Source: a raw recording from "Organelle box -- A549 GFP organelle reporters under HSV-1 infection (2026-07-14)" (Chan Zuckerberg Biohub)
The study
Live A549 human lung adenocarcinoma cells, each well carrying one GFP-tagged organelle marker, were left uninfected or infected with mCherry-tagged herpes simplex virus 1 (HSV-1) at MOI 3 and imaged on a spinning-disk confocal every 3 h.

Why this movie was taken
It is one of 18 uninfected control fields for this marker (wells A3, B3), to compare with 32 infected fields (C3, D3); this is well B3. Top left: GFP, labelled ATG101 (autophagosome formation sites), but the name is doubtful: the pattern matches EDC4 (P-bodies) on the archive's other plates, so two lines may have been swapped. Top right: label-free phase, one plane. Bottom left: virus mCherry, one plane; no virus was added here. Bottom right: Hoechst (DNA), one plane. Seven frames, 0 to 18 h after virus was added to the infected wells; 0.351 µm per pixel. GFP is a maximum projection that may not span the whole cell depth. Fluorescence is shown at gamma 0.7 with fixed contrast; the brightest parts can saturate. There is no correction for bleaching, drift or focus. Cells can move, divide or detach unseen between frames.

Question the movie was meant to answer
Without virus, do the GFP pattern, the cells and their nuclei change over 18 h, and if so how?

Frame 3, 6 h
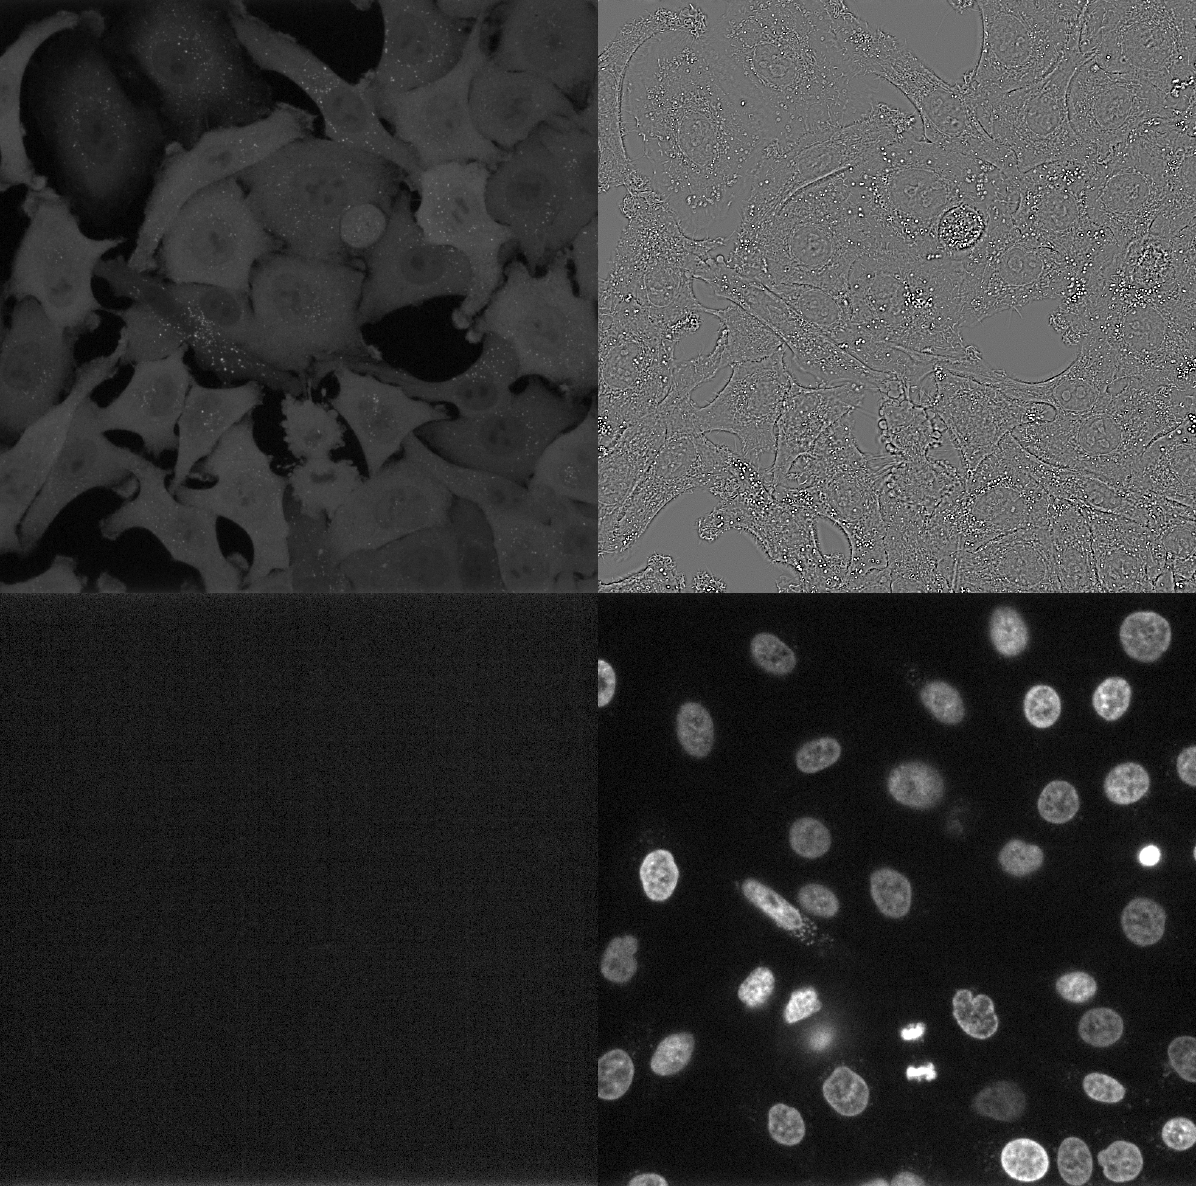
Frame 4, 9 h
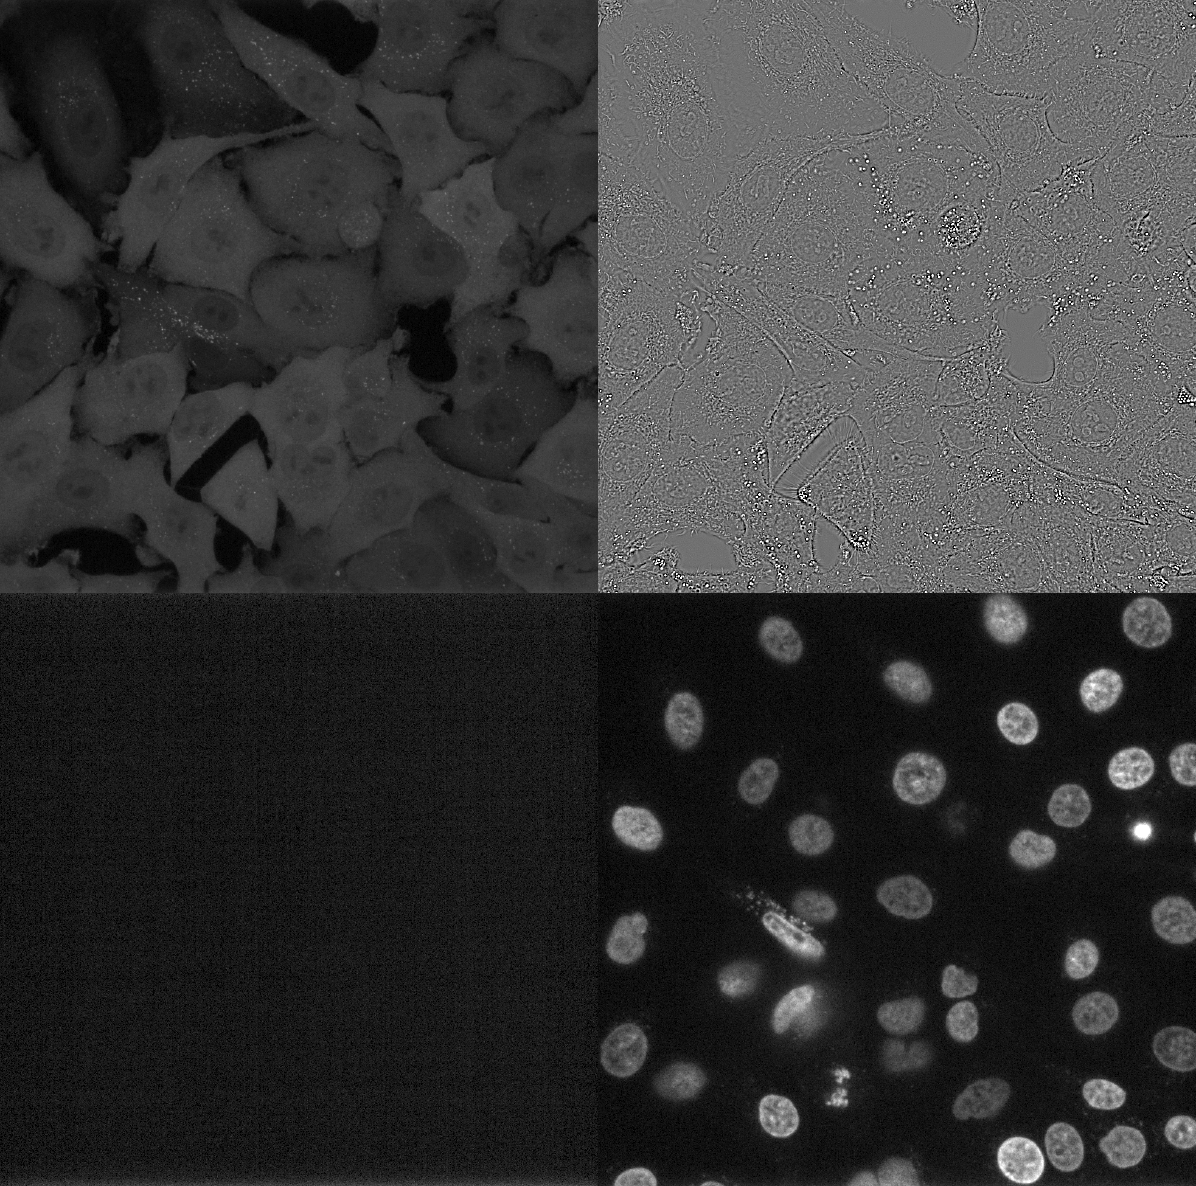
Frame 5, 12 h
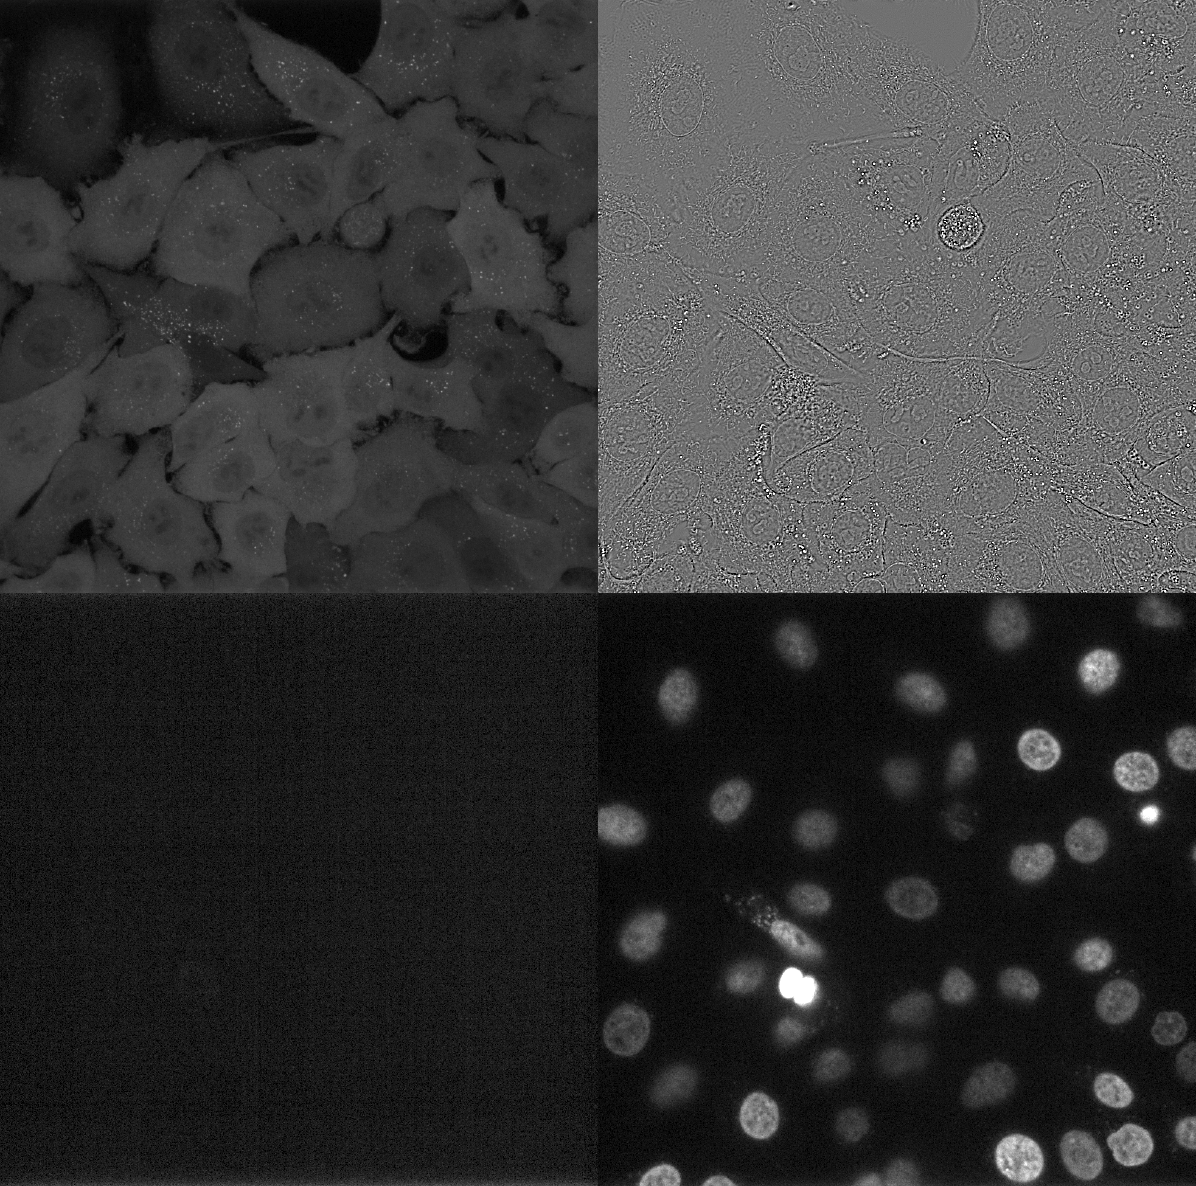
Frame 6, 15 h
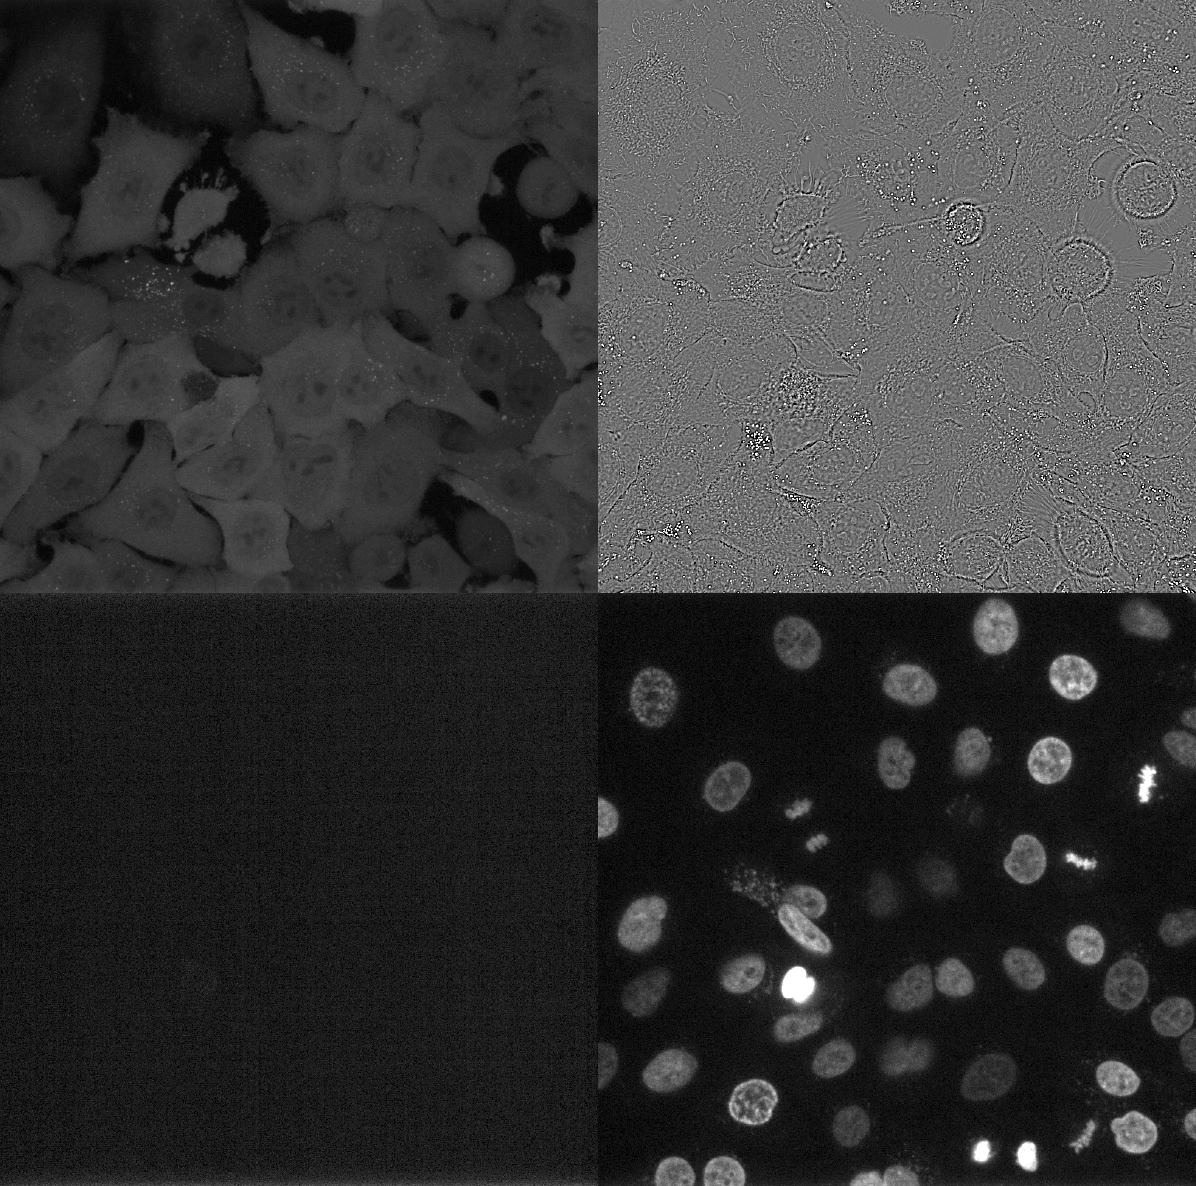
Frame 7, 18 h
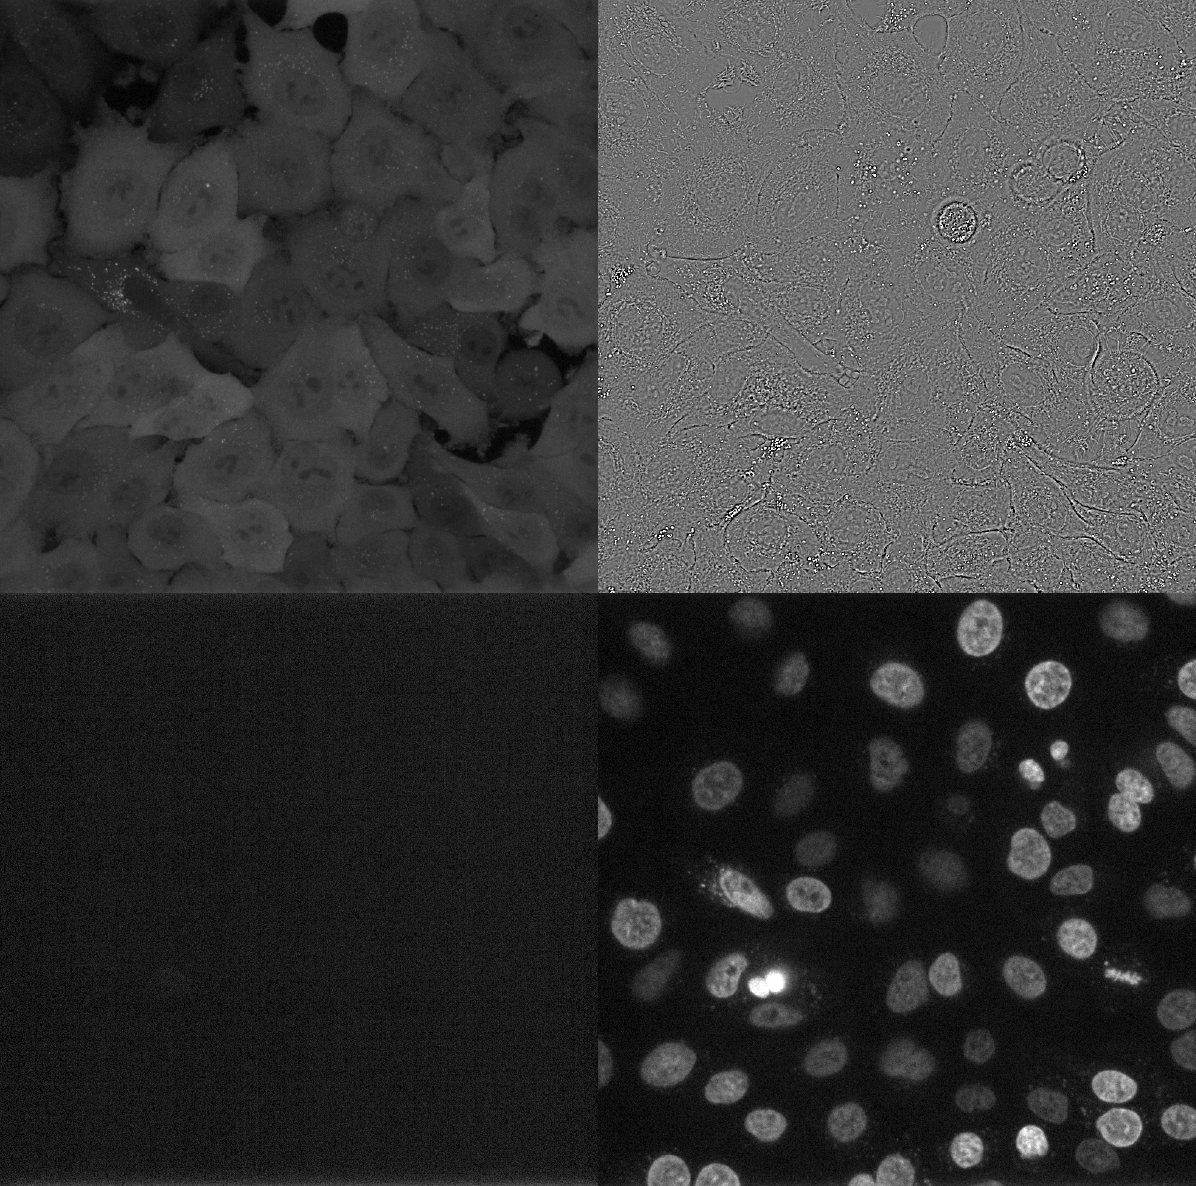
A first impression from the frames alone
One cell accumulates extranuclear Hoechst puncta in the region of its GFP foci. Seen: few Hoechst puncta at 0-3 h, many from 6 h to 18 h, sharing a region with a GFP cluster already present at 0 h. Measured in the summary: about a quarter to a half of the puncta coincide with a GFP dot, roughly twice chance. The cell keeps its slender nucleus and shows no division. Inference: a degradative compartment trapping Hoechst or autofluorescing, or DNA taken up from the saturated dead body lying close by. If the marker is an autophagy protein, selective autophagy of that cargo is a further possibility. Mitochondrial nucleoids or contaminating microbes would be expected in most cells to a similar degree, so one strongly affected cell makes them less likely. Nothing in the background explains it.

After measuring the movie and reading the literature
DNA-dye specks build up outside some nuclei
In an uninfected lung-cancer cell the blue DNA dye shows a growing cloud of tiny specks outside the nucleus, but similar bright specks appear in at least two other uninfected cells in a second field, one without any match to the green dots, so this is most likely ordinary dye-stained or glowing cell compartments.

Missing tests first: no lysosome or mitochondrion label and no dye-free cells exist, so identity and cause cannot be tested here. Two claims came out worse on rechecking: that one cell alone is strongly affected, and that the GFP overlap is firm at all late times.

What is seen. An elongated, GFP-dim cell in an uninfected A549 field gains extranuclear specks in the Hoechst channel, from one at 0 h to about ten at 9-12 h (visible). The 15 h count of thirty falls to twelve under a stricter nuclear mask, and inverted-image counts are high beside this crowded nucleus. The existence of the cloud is secure; its exact growth is not. The 12 h frame is as blurred as 0 h but shows the cloud, so field blur does not explain the rise. Hoechst is one plane, so a local depth change could add to it.

Link to GFP. Fine detail in both channels aligns better at zero shift than at any of 48 shifts at 9 and 12 h under both masks; at 15 and 18 h the stricter mask loses it (6 and 3 of 48 shifts do as well). At 9-18 h only 10-30% of specks have a GFP dot close by. The GFP panel is a maximum projection and Hoechst one slice, so dots from other depths add chance matches and dilute true ones. Bleed-through is excluded in the one cell tested: 39-71 much brighter GFP dots give no Hoechst signal.

Is the cell special? Not alone. Fainter specks appear in cells of 5 of 5 other movies opened. In 1 of 3 other control movies, B_3_6 from the same well, two further cells have specks about as bright; in one they also become visible after 0 h, and neither has robust GFP overlap (0 of 2). Specks therefore do not require GFP foci. The GFP cluster's persistence in the target while other foci fade may be a separate fact.

Inference. A lysosome-like compartment (about 45%) and mitochondrial nucleoids (about 35%) are both live options. Corpse DNA is unsupported: distance to saturated objects does not clearly predict speck number (rho -0.08, p 0.07), though that test is weak. Autophagy of DNA depends on a doubtful marker name.

Nearest opened paper: PMC6143240, where DNA dyes mark nucleoids in living cells. What remains is a modest local description: in three uninfected cells of two fields of one well, Hoechst specks outside the nucleus are bright. The record does not mention this. Practical use: specks of this kind exist without virus, so alone they are not evidence of virus DNA. Deciding test: dye-free cells, then LAMP1, TOMM20 and anti-DNA with DNase.

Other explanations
1. Mitochondrial nucleoids in well-stained cells (about 35%). For: scattered perinuclear puncta in further cells, often beside bright, large or double nuclei in the cells displayed (a selected set); no GFP link in an A_3_3 cell (r -0.01 to 0.03). Weak: count vs nuclear brightness rho 0.19, n=1,163 control nucleus-frames, not independent. Against: the target is coarse and grows while its nuclear signal falls from 104 to 82.
2. DNA taken up from dead cells (about 10%). For: the target lies near a saturated body. In B_3_6 the second cell has a saturated round nucleus of its own and the third follows a bright, possibly dividing pair at 0 h (by eye), so neither is a clean corpse neighbour. Against: across control nucleus-frames, rho with distance to saturated objects -0.08, p 0.07; weak, since those objects include mitotic and living nuclei. No uptake seen.
3. Selective autophagy of DNA (about 2%): needs a doubtful marker name; overlap low, absent in 2 of 2 other bright-punctum cells.
4. Microbes (about 4%): only about 6% of 1,163 control nucleus-frames reach 5 puncta (inverted 0.2%).
5. Focus or depth change alone (about 4%): argued against by 12 h only.

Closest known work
Nearest opened: PMC6143240 (passages), live nucleoid labelling with SYBR Gold; it states that DAPI and other DNA dyes were used for live nucleoids, swamped by nuclear signal. Same: dye puncta in cytoplasm. Differs: dedicated dye, TFAM label, no slow build-up in some cells. Left as new: only that Hoechst puncta of unknown identity become more visible over hours in a few uninfected A549 cells.
PMC4463621 (passages): nucleoids seen with DAPI/PicoGreen; no Hoechst, no time-dependent outliers.
PMC7674423 (passages): Hoechst is a weak base; free Hoechst is dim and acid lowers its DNA-bound fluorescence, which weakens simple acid trapping.
PMC4246133 (passages): green Hoechst 33258 needs strong acid (detectable at pH 3.0) or UV.
PMC8149644 (passages): cytosolic mtDNA puncta when lysosomal DNA degradation fails; antibody-identified in disease models.
PMC11468280 (passages): long-term Hoechst imaging; search words found no puncta report.
PMC6756094 (opened, search words found no match): lysosomal trapping of a fluorescent drug, by its abstract.
PMC6392149 (abstract only): Hoechst photoconversion mimics green signal.

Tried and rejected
A check: misplaced windows; discarded. A check: far shifts left the cluster; replaced. Checks undercount the target because dense puncta merge with its nucleus; their highest summed scores include bright debris. A check per-cell counts carry many inverted detections; only sharpness and nuclear level are used.
My earlier statement that no other movie had an equally bright cloud had not been tested systematically and was wrong. The automatic cluster hunt is itself unreliable: several A_3_3 hits (e.g. y120, x285) were texture in dim nuclei, and in infected frames positive and inverted counts match. It found, and views confirmed, the B_3_6 cells; their own inverted counts are 0-5. The y60 B_3_6 region's maximum values (up to 158) can include nuclear edge.
Stack at puncta, GFP excess: target 3.24 ± 0.76, B_3_6 y100 2.07 ± 0.27 (broad, may be a perinuclear gradient), A_3_3 0.51 ± 0.25; mCherry 0.53 ± 0.43, 0.76 ± 0.27, 0.24 ± 0.32; A_3_3 phase 3.72 ± 1.53. The B_3_6 y100 mCherry value is 2.8 SE from zero, unexplained.

